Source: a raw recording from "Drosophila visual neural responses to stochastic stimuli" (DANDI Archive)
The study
The authors image neurons of the motion-detection circuit in the optic lobe of living fruit flies during visual stimulation, and alter ion channel expression in single cell types to ask how the timing of excitatory and inhibitory inputs sets the speed tuning of motion detection.

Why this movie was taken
It is one of many recordings collected to measure visual responses of circuit neurons, with or without channel manipulation. This is a female control fly with no manipulation listed (Tm3_GC6f). Tm3 neurons, excitatory medulla inputs to the T4 motion detectors, express GCaMP6f, which brightens as calcium rises. Single panel, two-photon fluorescence in grey (930 nm excitation). The session used visual stimuli, but what was shown during this clip, and when, is not stored. The excerpt is raw frames 1897-2676 of 10105, four averaged per frame: 195 frames, 0 to 59.69 s, assuming 13 Hz (the series header says 3 Hz, taken as an error). Averaging blurs fast changes. Frames appear already motion-corrected, so jumps or black margins may occur; 1 px smoothing, fixed contrast, gamma 0.9, enlarged 2x. No bleaching correction. Stripes or uniform flicker are probably stray stimulus light. Scale not recorded; orientation may be rotated or mirrored.

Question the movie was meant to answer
How does calcium in unmanipulated Tm3 neurons behave over time during a visual stimulation session, and where, if anywhere, does it change?

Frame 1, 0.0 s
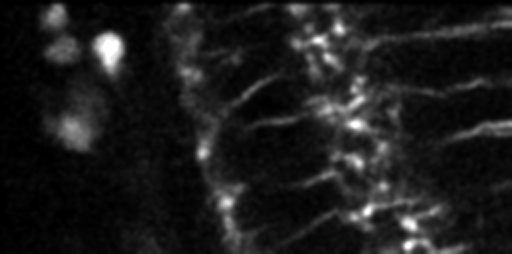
Tm3 neurons carry brightness signals through the medulla, part of the fly's optic lobe. From other work, lamina L1 neurons release glutamate that inhibits Tm3. When light increases, L1 releases less, so Tm3 depolarises, calcium enters, and its cholinergic terminals in the deepest medulla excite T4 motion detectors. Its axon then continues to the lobula. Each Tm3 samples several neighbouring columns, so a moving pattern should activate the array in sequence, and GCaMP6f should brighten wherever calcium rises. This unmanipulated fly shows the normal response with which channel-altered neurons can be compared.

The cells are cut lengthwise here. A few rounded somata lie in the cell-body rind, separated from a thin layer of arbors, probably the outermost medulla. Thin neurites run inward from it to a broader band of bright varicosities, probably around layers M4–M5, where Tm3 makes a second arbor. Axons continue beyond, so the terminals contacting T4 would probably lie outside the field, though this layer assignment is tentative.

The neurons already fluoresce throughout, brightest in one soma and in scattered varicosities. One frame cannot separate high calcium from more indicator, a thicker compartment or better focus, so this is only a starting level, not evidence of a visual response.

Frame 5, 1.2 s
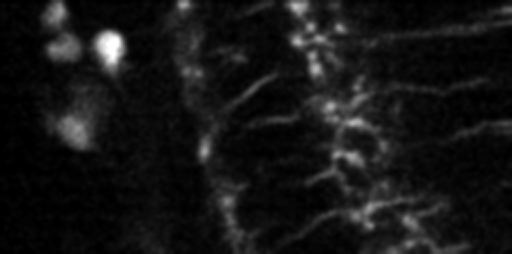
Calcium probably falls in the Tm3 neurites here, though a small shift in focal depth explains at least part of the dimming. From 0 to 0.6 s the arbors hold a steady level. Then varicosities in the inner arbor layer, the outer arbors and the axons leaving the layer fade together by 0.9 s, and further by 1.2 s, while the somata stay about as bright.

A shared fall across columns would fit a field-wide loss of ON drive: if light dropped, L1 would release more glutamate and hyperpolarise Tm3, closing calcium channels, and GCaMP6f would lose signal over a few hundred milliseconds. Somata would lag because they lie at the end of a thin neurite and clear calcium slowly.

Against a purely neural cause, a few varicosities near one edge hold or gain brightness, and thin branches outline new loops, as when the brain moves axially. Thick somata would hide such a shift. Recovery in the same varicosities with unchanged shapes would favour calcium.

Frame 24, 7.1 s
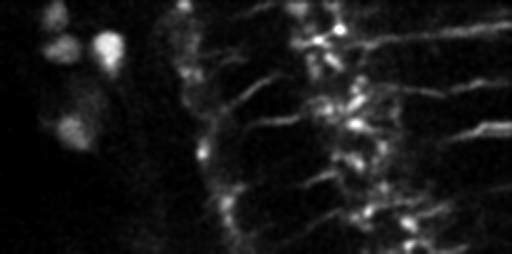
Tm3 neurites probably lose calcium slowly and then regain it, and the recovery begins before the brain seems to change depth. From 1.2 to 4.3 s the varicosities, outer arbors and axons keep fading with little change in shape, more slowly than GCaMP6f usually decays, so the indicator is not simply clearing after one brief event. Either ON drive stays low or the tissue drifts slowly. By 5.2 s several of the same processes brighten slightly, meeting the earlier test for calcium.

At 5.8 s axons and deeper inner-layer varicosities gain well over half in a single 0.3 s step, while varicosities on the layer's outer side keep their brightness. Renewed light could produce this by relieving L1 inhibition. The outer-side pair and the loop outline weaken afterwards, at 6.5 s, so a depth shift probably follows and adds to the contrast as the axons reach two to three times their low level by 7.1 s.

Somata are not steady. Three of the four dim by a quarter to a third up to about 5 s and then recover by about a quarter by 7.1 s, climbing more gradually than the axons, as expected if somatic calcium follows slowly. The fourth changes little. Without stimulus timing, none of this can yet be assigned to a visual response.

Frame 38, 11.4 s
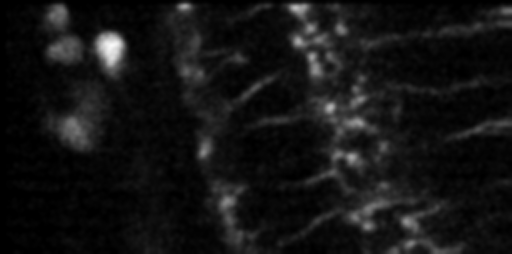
Tm3 neurons probably hold raised calcium for about 4 s and then lose it, with a return shift in depth starting just before the fall. From 7.1 to 10.8 s the varicosities and axons stay bright, with dips of up to about a quarter near 8.0 and 10.2 s. That is a long level for Tm3, whose responses to light steps in other work are transient (PMC6845231).

The order of events separates movement from calcium. At 10.8 s the outer-side varicosities and the loop outline return abruptly while the axons are still at their raised level, so the tissue probably moves first. The axons then halve by 11.4 s along unchanged paths, together with inner-layer varicosities across columns. Refocusing alone would not be expected to dim every axon in this way after the loop has already reopened, so a field-wide loss of ON drive is the better explanation for most of that fall.

Somata lag the neurites: three of the four keep brightening slightly to about 9.5 to 9.8 s and have lost 15 to 20% by 11.4 s. The fourth dims during the raised phase instead, so movement may contribute to the somatic signals.

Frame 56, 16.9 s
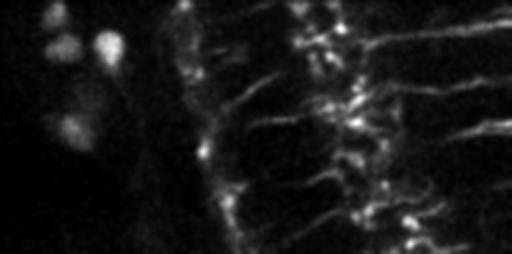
Tm3 neurites probably regain calcium at the end of this interval, although the brain again changes depth. From 11.4 to 14.2 s the varicosities and axons fade to a low, slightly unsteady level. They lift a little at 15.1 s, slip back, and then gain by about three quarters in one step at 15.7 s and further at 16.0 s. GCaMP6f could rise that fast if returning light relieved L1's inhibition across columns.

Axons leaving the inner layer brighten along unchanged paths, and spots in the outer arbors join them, while the outer-side varicosity pair is still at its former level at 15.7 s. This supports calcium. Movement follows: at 16.3 s every neurite dims together for a single frame, the outer-side pair to about half, and the loop outline weakens. The axons recover and exceed their earlier level by 16.9 s, but the pair does not fully return. So brief a dip, shared even by varicosities that did not join the rise, is more likely a jolt of the brain than lost drive.

Somata follow slowly. Three of the four lose about a fifth to a quarter by 14 s and then regain much or all of it by 16.9 s, while the fourth brightens during the low phase and dims as the neurites rise. The two rises come roughly 10 s apart, which could reflect repeated stimulus epochs, recurrent movement, or both.

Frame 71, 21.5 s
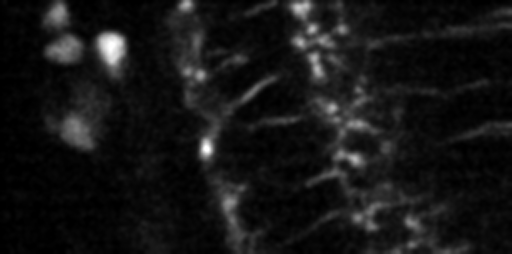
Tm3 neurons probably stay active for about 4 s and then lose calcium together, although the brain also seems to shift depth near the end. From 16.9 to 20.9 s the inner-layer varicosities and axons hold a raised level, with a dip of about a fifth near 19 s. By 21.5 s they dim sharply across columns, axons included, along unchanged paths and to less than half. A fall within about 0.6 s suits GCaMP6f decay once ON drive stops.

One outer-arbor spot and the varicosity pair on the layer's outer side brighten by 20.9 s, before the axons fall, so a shift in focus probably begins first, as it did before the 11.4 s fall. The loops then reopen.

Three of the four somata brighten by about a fifth to a third during this raised phase and only begin to slip by 21.5 s, so somatic calcium probably accumulates and clears more slowly than in the neurites. The fourth dims and then recovers, which calcium shared by all cells would not explain.

Falls now recur near 1, 11 and 21 s, with rises near 6 and 16 s. This regularity favours stimulus epochs. Because Tm3 responds transiently to steady light in other work (PMC6845231), a sustained plateau would suggest repeated drive, such as motion or flicker, but stimulus-locked movement remains possible.

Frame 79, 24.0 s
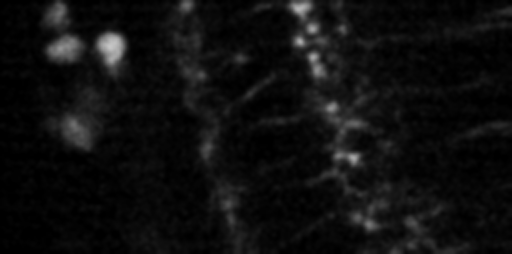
Tm3 neurons probably keep losing calcium after the sharp drop at 21.5 s, this time with little sign of refocusing. The outer arbors, the neurites linking the two layers and the axons fade together along unchanged paths, while the inner-layer loops keep their shape. Varicosities on that layer's outer side hold up best, so the loss is uneven within the arbor. A tail of over 2 s outlasts usual GCaMP6f decay, suggesting that calcium itself falls slowly as ON drive stays low, though slow drift could add to it.

The bright outer-arbor spot lags the axons: it has faded only modestly by 21.8 s and then drops steeply by 22.5 s. Because its neighbours are not redrawn, its earlier rise may have been local calcium rather than the focus shift I proposed.

Three of the four somata, including the brightest, dim gradually by nearly a third, well behind the axons. Slow clearance of somatic calcium would produce this. The soma beside the brightest one stays at its level, so either that cell does not share the response or a small depth change masks it.

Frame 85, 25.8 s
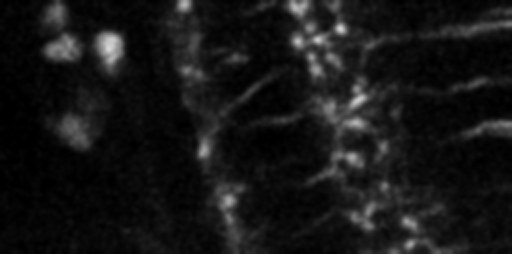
Tm3 neurons probably begin a third calcium rise here, after about 1.5 s at a low level. Until 25.5 s the varicosities and axons only flicker weakly, so the slow decline has levelled off. By 25.8 s, within a single 0.3 s step, the axons, the varicosities on the inner layer's deeper side and several outer-arbor spots brighten together across columns, the axons nearly doubling. GCaMP6f can rise this fast if returning light relieves L1's inhibition.

Most processes keep their paths, and the loop stays outlined, which supports calcium, as it did in the first step of the two earlier rises. Some refocusing remains likely, because one outer-side varicosity loses its compact shape and its neighbours barely gain as the deeper ones flare. Those deeper varicosities may instead carry the larger response. The three somata that dimmed are still near their low level, up by no more than about a tenth.

Rises near 6, 16 and 26 s strengthen the case for stimulus epochs about 10 s apart, though stimulus-locked movement is still possible.

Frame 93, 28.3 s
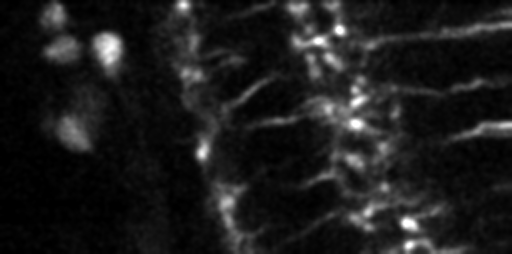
Tm3 neurons probably keep gaining calcium, with sharp interruptions, and their somata now join. The axons and deeper varicosities hold at 26.2 s while the outer arbors slip, climb by 26.5 s, fall back by about a quarter at 26.8 s, recover by 27.1 s and are highest at 28.3 s. Drive that keeps fluctuating, such as motion or flicker, could produce this climb, whereas a single light step should give Tm3 an early peak and decay. The one-frame dip at 26.8 s is different: the outer-arbor spots and the outer-side varicosities that did not join the rise fall with everything else, so a brief movement of the brain is more likely there than lost drive.

The gain is local. One varicosity bordering the inner-layer loop and another deeper in that layer become much brighter in place, while the pair across the loop dims and only recovers. The varicosities may differ in calcium entry, or their columns may see different parts of the stimulus. The axons and the neurites linking the layers also brighten and look sharper, and thin branches emerge more clearly, so slight refocusing probably contributes.

Three of the four somata brighten by about 20 to 35% over these 2.5 s, later and more smoothly than the neurites. Slow somatic calcium is the simplest reading, but the fourth soma dims slightly, so depth may contribute.

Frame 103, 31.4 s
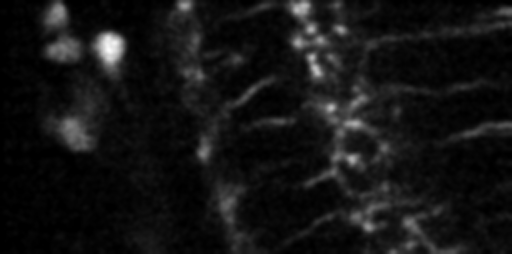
Tm3 neurons probably reach their peak at 28.6 s, hold raised calcium for about 2 s more and then lose it quickly, with a focus change again mixed into the fall. The inner-layer varicosities and axons drop by about a third at 29.2 s, recover by 29.8 s and keep a raised level to 30.8 s. The outer-side pair falls with them at 29.2 s, so brief movement probably explains much of that dip. Continued drive would explain the plateau better than one transient ON response.

Between 30.8 and 31.4 s the axons halve along unchanged paths, the outer-arbor spots fade and the deeper varicosities collapse across columns, as expected if ON drive stops. However, the outer-side varicosities have already brightened by 30.8 s, one then brightens further while its partner fades, the loop reopens, and a thin branch emerges where a deep varicosity had shone. Depth probably shifts too, and begins slightly before the axons fall.

Three of the four somata keep brightening to about 30.8 s, when the neurites have long levelled off, and then start to dim. The fourth moves the opposite way. This delay fits slow accumulation of calcium in the somata, though the odd cell leaves room for movement.

Falls near 1, 11, 21 and 31 s now alternate with rises near 6, 16 and 26 s, suggesting roughly 5 s epochs, though periodic movement could follow the same schedule.

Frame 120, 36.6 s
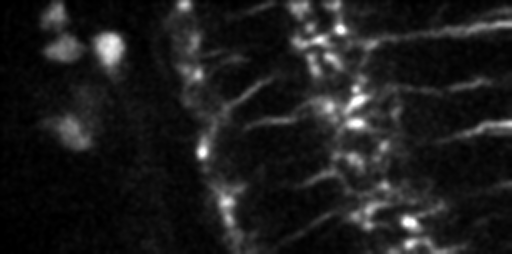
Tm3 neurons probably lose calcium slowly for about 4 s and then regain it abruptly, in a fourth cycle close to the 10 s schedule. From 31.4 to 35.7 s the inner-layer varicosities, outer arbors and axons fade with small fluctuations while keeping their layout, so calcium probably drifts down as ON drive stays low, with little refocusing. Between 35.7 and 36.6 s the axons, outer-arbor spots and deeper inner-layer varicosities brighten together across columns, two- to threefold, as expected if light relieves L1's inhibition.

Several axons keep their paths, supporting calcium, but a linking neurite becomes traceable further and the loop's rim is partly replaced by a compact bright varicosity, so depth probably shifts as well. The outer-side varicosity pair gains only about 30%, much less than the deeper side, suggesting a repeatable difference in response within the arbor or the same repeated shift.

Three of the four somata, including the brightest, dim by about a quarter to a third to a minimum between about 34.5 and 35.7 s and then regain 30 to 40% by 36.6 s. They therefore share the cycle at lower amplitude, while the fourth changes little.

Rises near 6, 16, 26 and 36 s make spontaneous, irregular activity unlikely, though stimulus-locked movement remains possible.

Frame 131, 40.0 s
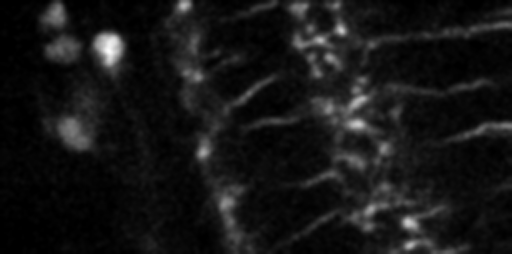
Tm3 neurons probably hold raised calcium for about 2 s and then lose it gradually, before the abrupt fall that the 10 s schedule would predict near 41 s. The brightest inner-layer varicosities stay high to about 38.5 s, then dim at 39.4 and further at 40.0 s, along with axons and outer-arbor spots, mostly without being redrawn. That favours falling calcium over a large shift in depth, perhaps because Tm3 adapts within the epoch or its ON drive weakens. This plateau is less sustained than the earlier ones, so the drive need not be constant from cycle to cycle.

The timing differs within the arbor. The varicosity pair on the layer's outer side weakens by 38.2 s and one member partly returns at 40.0 s, while a deeper spot on the loop's rim brightens to 38.5 s before fading. Lower linking neurites stay traceable or sharpen as the varicosities dim, so slight refocusing probably contributes. Three of the four somata rise a little further to about 38.5 to 39 s and then lose some 10 to 20% by 40.0 s, a smaller and later decline than in the neurites.

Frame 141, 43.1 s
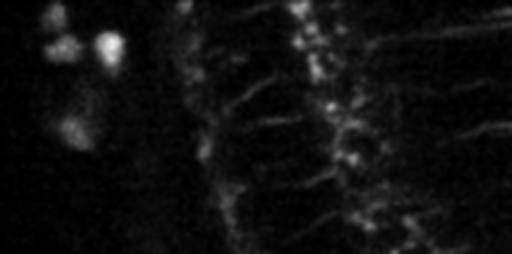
Tm3 neurons probably regain calcium briefly and then lose it abruptly, close to the expected 41 s fall. By 40.6 s the deeper inner-layer varicosities, axons and outer-arbor spots brighten in place and stay high to 40.9 s, but the axons and deeper varicosities reach only about four fifths of their plateau early in this epoch. A brief dip near 40.0 s was therefore superimposed on a real decline, which adaptation or weakening ON drive could explain.

By 41.5 s the axons and deeper varicosities dim sharply across columns. They level off around 42.2–42.5 s and are lower again by 43.1 s, as expected if L1 inhibition returns and calcium then drains slowly. However, the outer-side varicosities keep much of their signal and the loop's outer rim emerges; the pair had already brightened at 40.9 s, before the axons fell, so depth probably shifts too.

The somata separate after the fall. Three of the four, including the brightest, dim by about a fifth to a quarter from 40.9 to 43.1 s, lagging the axons, while the soma beside the brightest gains signal. A soma is unlikely to gain calcium as its arbor loses drive, so that one cell probably reflects the depth shift. The fifth fall on schedule strengthens the periodicity, but does not separate stimulus from stimulus-locked movement.

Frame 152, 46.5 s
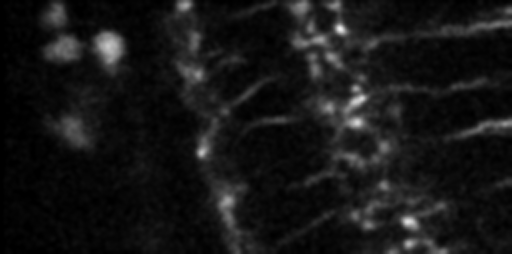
Tm3 neurons probably regain calcium in a fifth cycle, again close to the 10 s schedule. From 43.1 to 45.5 s the varicosities, outer arbors and axons stay low and nearly flat, as expected while ON drive is weak. Several axons and the deeper inner-layer varicosities brighten by 45.8 s, dip at 46.2 s and reach about twice their low level at 46.5 s, when outer-arbor spots join them.

The order helps separate the causes. At 45.8 s the axons and deeper varicosities have already gained more than half along familiar paths, while the loop's outer rim and the outer-side varicosities are unchanged. At 46.2 s all neurites dim together, the outer-side pair most of all, which suggests an abrupt movement of the brain. By 46.5 s the rim has faded, its deeper side has emerged and the outer-side varicosities stay dim. Calcium therefore probably begins to rise before most of the depth shift, which then adds to the contrast.

The somata are at or near their lowest here. Three of the four decline to about 46.2 s and have barely begun to recover by 46.5 s, so any somatic rise starts later than in the axons.

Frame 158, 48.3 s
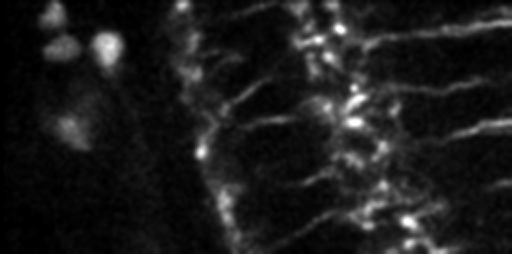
Tm3 neurons probably stay in the raised phase of this fifth cycle, with calcium fluctuating and then climbing again. Inner-layer varicosities and outer-arbor spots brighten by 46.8 s, dip together around 47.4 to 47.7 s, then recover and reach the highest level of this interval at 48.3 s. The loop and most axons keep their layout throughout, so refocusing probably plays a smaller part than it did at the rise itself. Drive that fluctuates within the epoch, such as motion or flicker, would relieve L1's inhibition repeatedly and explain this better than one light step, although the outer-side pair dips too, so brief movement may add to it.

The late gain is strongest in varicosities bordering the loop and those just outside it, while the axons gain less. Linking neurites also sharpen, so a small depth shift may contribute. Three of the four somata climb by about a quarter to nearly a half over these 2 s, well after the axons first rose, as expected for slow calcium accumulation in the cell body.

A dip followed by a late peak also occurred in the third cycle, with its maximum at 28.6 s, hinting at a similar stimulus, although two cycles could match by chance.

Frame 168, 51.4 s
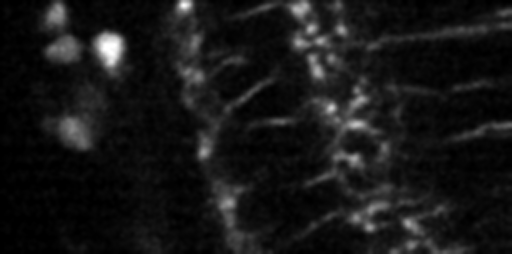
Tm3 neurons probably hold raised calcium for about 2.5 s more and then lose it abruptly, the sixth fall on the 10 s schedule. The varicosities bordering the loop peak until 48.9 s, step down by about a fifth at 49.2 s, stay there to about 50.2 s and partly recover by 50.8 s. By 51.4 s they dim sharply together with the axons, which keep their paths, and several outer-arbor spots, as expected if ON drive stops and L1's inhibition returns.

Focus again contributes. The loop's outer rim is sharp at 48.9 to 49.2 s, as the signal steps down, and again around 51.1 to 51.4 s, when outer-side varicosities hold their signal and linking neurites stay traceable. Earlier dips within an epoch, which I attributed to fluctuating drive, may therefore be partly brief movement. At 49.8 s, however, the rim has softened while the varicosities remain dim, so a calcium component is still plausible.

The brightest soma gains about a fifth across this raised phase and has hardly begun to fall at 51.4 s, when the axons have already lost a third of their signal; two others gain less. The shared axonal loss is the better evidence for falling calcium, but stimulus-locked movement remains possible.

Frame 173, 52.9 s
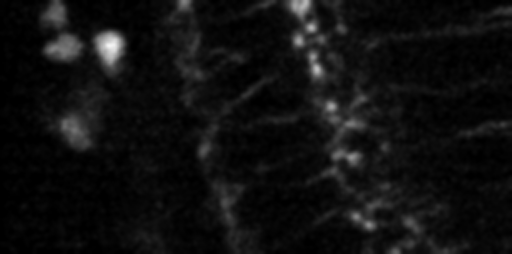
Tm3 neurons probably keep losing calcium after the sixth fall, quickly at first and then more slowly. The axons, outer arbors and deeper inner-layer branches dim together across columns by about 52.0 s, mostly along unchanged paths. The outer arbors then fade further to 52.9 s, while the axons level off and flicker weakly. This resembles the tail after the 21.5 s drop, as expected if ON drive stays low and residual calcium is pumped out.

The loss is again uneven: compact varicosities on the inner layer's outer side hold their signal, perhaps because their resting calcium or indicator content is higher, or because they sit better in focus. The loop's outer rim fades with the axons, so calcium loss could explain it, though some refocusing may contribute.

Three of the four somata dim by about 20 to 30% from 51.4 to 52.9 s, later than the axons, while the soma beside the brightest gains slightly. Slow clearance of somatic calcium in most cells would do this, but a small depth shift could account for the odd one out and part of the rest.

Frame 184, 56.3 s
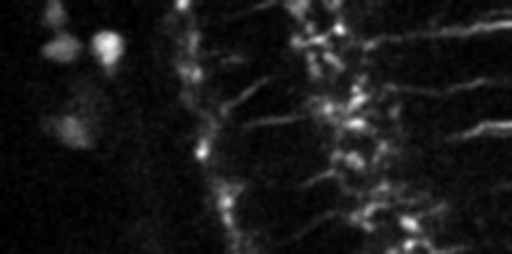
Tm3 neurons probably regain calcium in a sixth cycle, again on the 10 s schedule. Until 55.7 s the axons and both arbor layers stay low and only flicker, so the decline after the sixth fall has bottomed out and ON drive probably remains weak. The axons and deeper inner-layer varicosities nearly double at 56.0 s, and by 56.3 s they and the outer-arbor spots have brightened strongly together across columns, fast enough for GCaMP6f if returning light relieves L1's inhibition.

The oblique branch beside the loop and the loop segment next to it were already faintly visible at low level and now flare in place, as the axons do, which favours calcium over new branches entering the plane. Depth probably still shifts somewhat, because the outer-side varicosity pair dims and blurs while a faint process beside it sharpens. That split between the layer's two sides recurs at most rises, so the outer-side varicosities may instead respond weakly.

Three of the four somata reach their low point around 55 s, later than the axons, and then begin a small recovery. The fourth brightens through the low phase and dims as the neurites rise, as it has done before.

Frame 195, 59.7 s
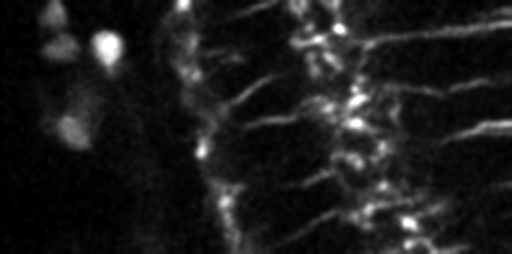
Tm3 neurons probably hold raised calcium through the rest of the clip, fluctuating rather than decaying as a single light step would predict. The inner-layer varicosities and axons gain further by 56.9 s, dip with the outer arbors by about a quarter at 57.8 s, then recover in place by 58.5 s and stay high to 59.7 s. The dip may not be purely calcium: the oblique linking neurite stays traceable, even lengthens, while the varicosities fade, and the outer-side pair dims with them, so a brief depth shift probably contributes. Linking neurites also end up sharper than at 56.3 s, again suggesting slight refocusing.

Three of the four somata brighten by about a quarter to nearly two fifths from 56.3 to 59.7 s and are still climbing when the axons have levelled off. The fourth dims by about a tenth.

Over the minute, arbors and axons switch between low and raised levels about every 5 s, and most somata follow with a smaller, slower cycle that lags by about 1 s. The next fall, due near 61 s, lies outside the clip. Stimulus epochs driving Tm3 through relief of L1 inhibition remain the likeliest cause, but without stimulus timing, movement locked to the same schedule cannot be excluded.

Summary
Tm3 neurons carry light-increment signals through the medulla. From other work, brightening lowers glutamate release from L1, which frees Tm3 from inhibition, with GABAergic inhibition also shaping the ON response (PMC6845231); calcium then enters, and Tm3 excites T4. GCaMP6f reports that calcium.

Here the arbors and axons alternate between raised and low signal about every 5 s. Rises come near 6, 16, 26, 36, 46 and 56 s, and falls near 1, 11, 21, 31, 41 and 51 s. Deeper inner-layer varicosities and axons differ roughly threefold between the two levels, outer arbors and linking neurites less than twofold. They switch together across columns, usually within a second, fluctuate while high, and fade slowly after each fall. Three of the four somata follow at low amplitude, about 25%, and lag the axons by about 1 s; the fourth weakly does the reverse. The raised level at 59.7 s resembles that at 0 s, so there is little lasting loss.

The likeliest cause is field-wide, repeated stimulus epochs driving Tm3. Three other control recordings from the same dataset, two from other flies, show the same 10 s period with hardly any branches dimming as the rest brighten. In this fly the brain probably also shifts depth on that schedule, and brief whole-field dips near 16.3, 26.8, 29.2 and 46.2 s are probably mostly movement.

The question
The movie answers this largely, but not completely. Calcium in unmanipulated Tm3 probably cycles with a period near 10 s in the axons, deeper inner-layer varicosities and outer arbors, and probably, more weakly and slowly, in most somata. Compare the raised state at 0.0, 48.3 and 59.7 s with the low state at 24.0 and 35.7 s. The best evidence for calcium is the axons, which dim and brighten along unchanged paths, and the order of events: at most rises axons brighten one step before branches are redrawn (5.8, 15.7, 25.8, 45.8 s), and before most falls the outer-side varicosities return while the axons are still high (10.8, 20.6, 30.8, 40.9 s). Movement and calcium are therefore separable in time, although amplitudes remain unreliable. Without stimulus timing, no rise can be called a visual response, and the period depends on the assumed 13 Hz.

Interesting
1. Raised signal lasts about 5 s, with dips and late peaks (28.6 and 48.3 to 48.9 s), although Tm3 responds transiently to light steps in other work (PMC6845231). The drive may be motion or flicker, or a held depth shift may mimic part of a plateau. Confidence is fairly high for the plateau and low for its cause. Aligning stimulus logs with a calcium-insensitive red reference would test this.

2. Outer-side inner-layer varicosities gain little at rises and often hold or brighten around falls; one pair averages about 15% lower in the raised phase. Calcium entry could differ between sublayers of one Tm3, or different depths may be sampled. The absence of such a reversal in the other controls favours depth. Confidence is low. Volumetric imaging of single labelled Tm3 cells would decide.

3. Three somata rise slowly through each raised phase and fall slowly after it. Calcium may enter little and clear slowly at the end of a thin neurite, and a bright soma in another recording of this fly also follows its arbor. Confidence is fairly high that the somatic signal cycles, moderate that calcium causes it, because the fourth soma reverses and the somata also shift slightly with the cycle. Simultaneous soma and axon imaging with a reference dye would distinguish these explanations.

